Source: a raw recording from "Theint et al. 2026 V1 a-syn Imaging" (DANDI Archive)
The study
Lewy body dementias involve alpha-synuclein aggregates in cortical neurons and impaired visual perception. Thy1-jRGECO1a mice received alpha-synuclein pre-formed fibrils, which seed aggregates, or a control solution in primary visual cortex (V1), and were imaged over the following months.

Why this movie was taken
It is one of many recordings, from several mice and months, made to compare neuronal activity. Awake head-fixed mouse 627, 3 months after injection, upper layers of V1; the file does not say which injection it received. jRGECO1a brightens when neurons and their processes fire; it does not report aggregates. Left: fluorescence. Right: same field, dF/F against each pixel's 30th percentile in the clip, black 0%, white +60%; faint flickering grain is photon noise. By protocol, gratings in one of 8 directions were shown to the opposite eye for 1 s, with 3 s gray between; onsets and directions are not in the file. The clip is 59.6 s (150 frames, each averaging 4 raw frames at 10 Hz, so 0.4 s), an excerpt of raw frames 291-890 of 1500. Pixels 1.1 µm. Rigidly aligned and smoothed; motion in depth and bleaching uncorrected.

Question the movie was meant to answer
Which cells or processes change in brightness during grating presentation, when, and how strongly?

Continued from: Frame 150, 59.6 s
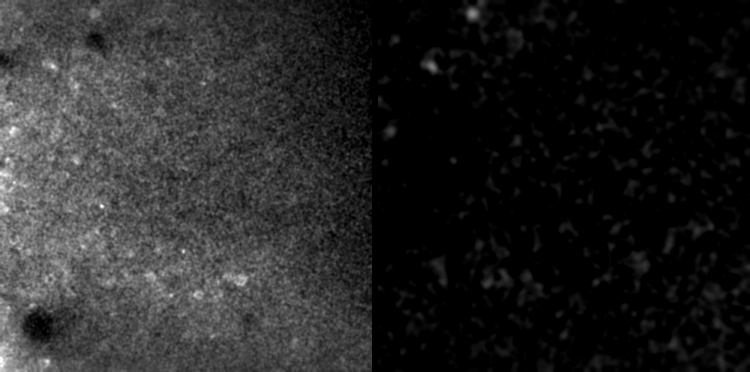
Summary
Thy1-jRGECO1a neurons brighten when spikes admit calcium and fade as it is cleared, with a half-time of 0.11-0.18 s in other, anesthetized mice [PMC6181368], while the surrounding neuropil reports pooled dendritic and axonal signal. Here the neuropil brightens briefly every 4 s, at 2.0, 6.0, 10.0 s and so on to 58.0 s; 14 of these 15 moments are local peaks, and only 38.0 s fails. On top of this, small, changing groups of somata fire. A distant soma in the upper neuropil rises with the cycle. The soma midway between the vessels brightens at 11.6 s and again at 12.8-13.2 s. The soma adjoining the persistently bright cell flares at 20.4 s. A soma between the largest vessel and the persistent cell peaks at 43.6 s, and two mid-field somata at 44.8 s, the lower fading over 1.6 s. A soma near the upper vessel stays high at 47.6-48.8 s, one about 30 µm from the persistent cell peaks at 55.6 s, and three somata brighten together at 58.8 s. Shared dips recur, for example at 8.4, 18.4, 27.2, 38.8 and 51.2-51.6 s. Resting structures keep their outlines through peaks and dips, so changing network activity explains these better than movement in depth.

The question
The movie answers this better than the missing onset times suggest. Neuropil fluorescence averages almost 9% higher at the 4 s peaks than over the next 1.2 s. Many sites repeat at 4.0 s but hardly any at neighbouring periods, and five other recordings of the study show the same period, so gratings probably drive this activity. The rise is larger where tissue is brighter, so light from the screen could add to it but not explain it all. The distant soma is the best responder: it rises about 20-50% in 12 of 15 cycles, with or within 0.4 s of the neuropil peak, and usually stays up for about 1 s. A soma near the upper vessel at 10.0 s and one up-field of the largest vessel at 14.0 and 30.4 s also favour this phase, while the soma beyond the largest vessel favours a phase nearly 2 s later. The largest single events, such as 43.6 and 55.6 s, reach about 65-70% above their surroundings but keep no simple cycle. Whether the neuropil peak marks grating onset or offset, which directions cells prefer and whether alpha-synuclein matters remain unanswered.

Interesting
1. The distant soma responds unequally: strongly at 14.4, 22.0, 30.4 and 46.4 s, weakly or not at all at 38.0, 42.0 and 58.0 s. This could reflect direction tuning, adaptation or changing arousal. I have high confidence in its 4 s locking and low confidence in the cause. Logged directions and repeated trials would test this.

2. Some neurons fire repeatedly outside a simple rhythm. The soma between the largest vessel and the persistent cell brightens at 1.2, 7.6, 15.6, 40.0 and 43.6 s. Its events are fairly certain; tuning, spontaneous bursting and hyperexcitability all remain possible. Gray-screen periods and a known treatment label would separate these.

3. A few tiny puncta stay bright with little dF/F change; one in the mid-field neuropil persists throughout. In other work jRGECO1a accumulates in lysosomes [PMC4846379], and lipofuscin autofluoresces, so either could explain them. Their stability is fairly certain, their identity a guess. Spectral imaging and LAMP1 staining could separate these.

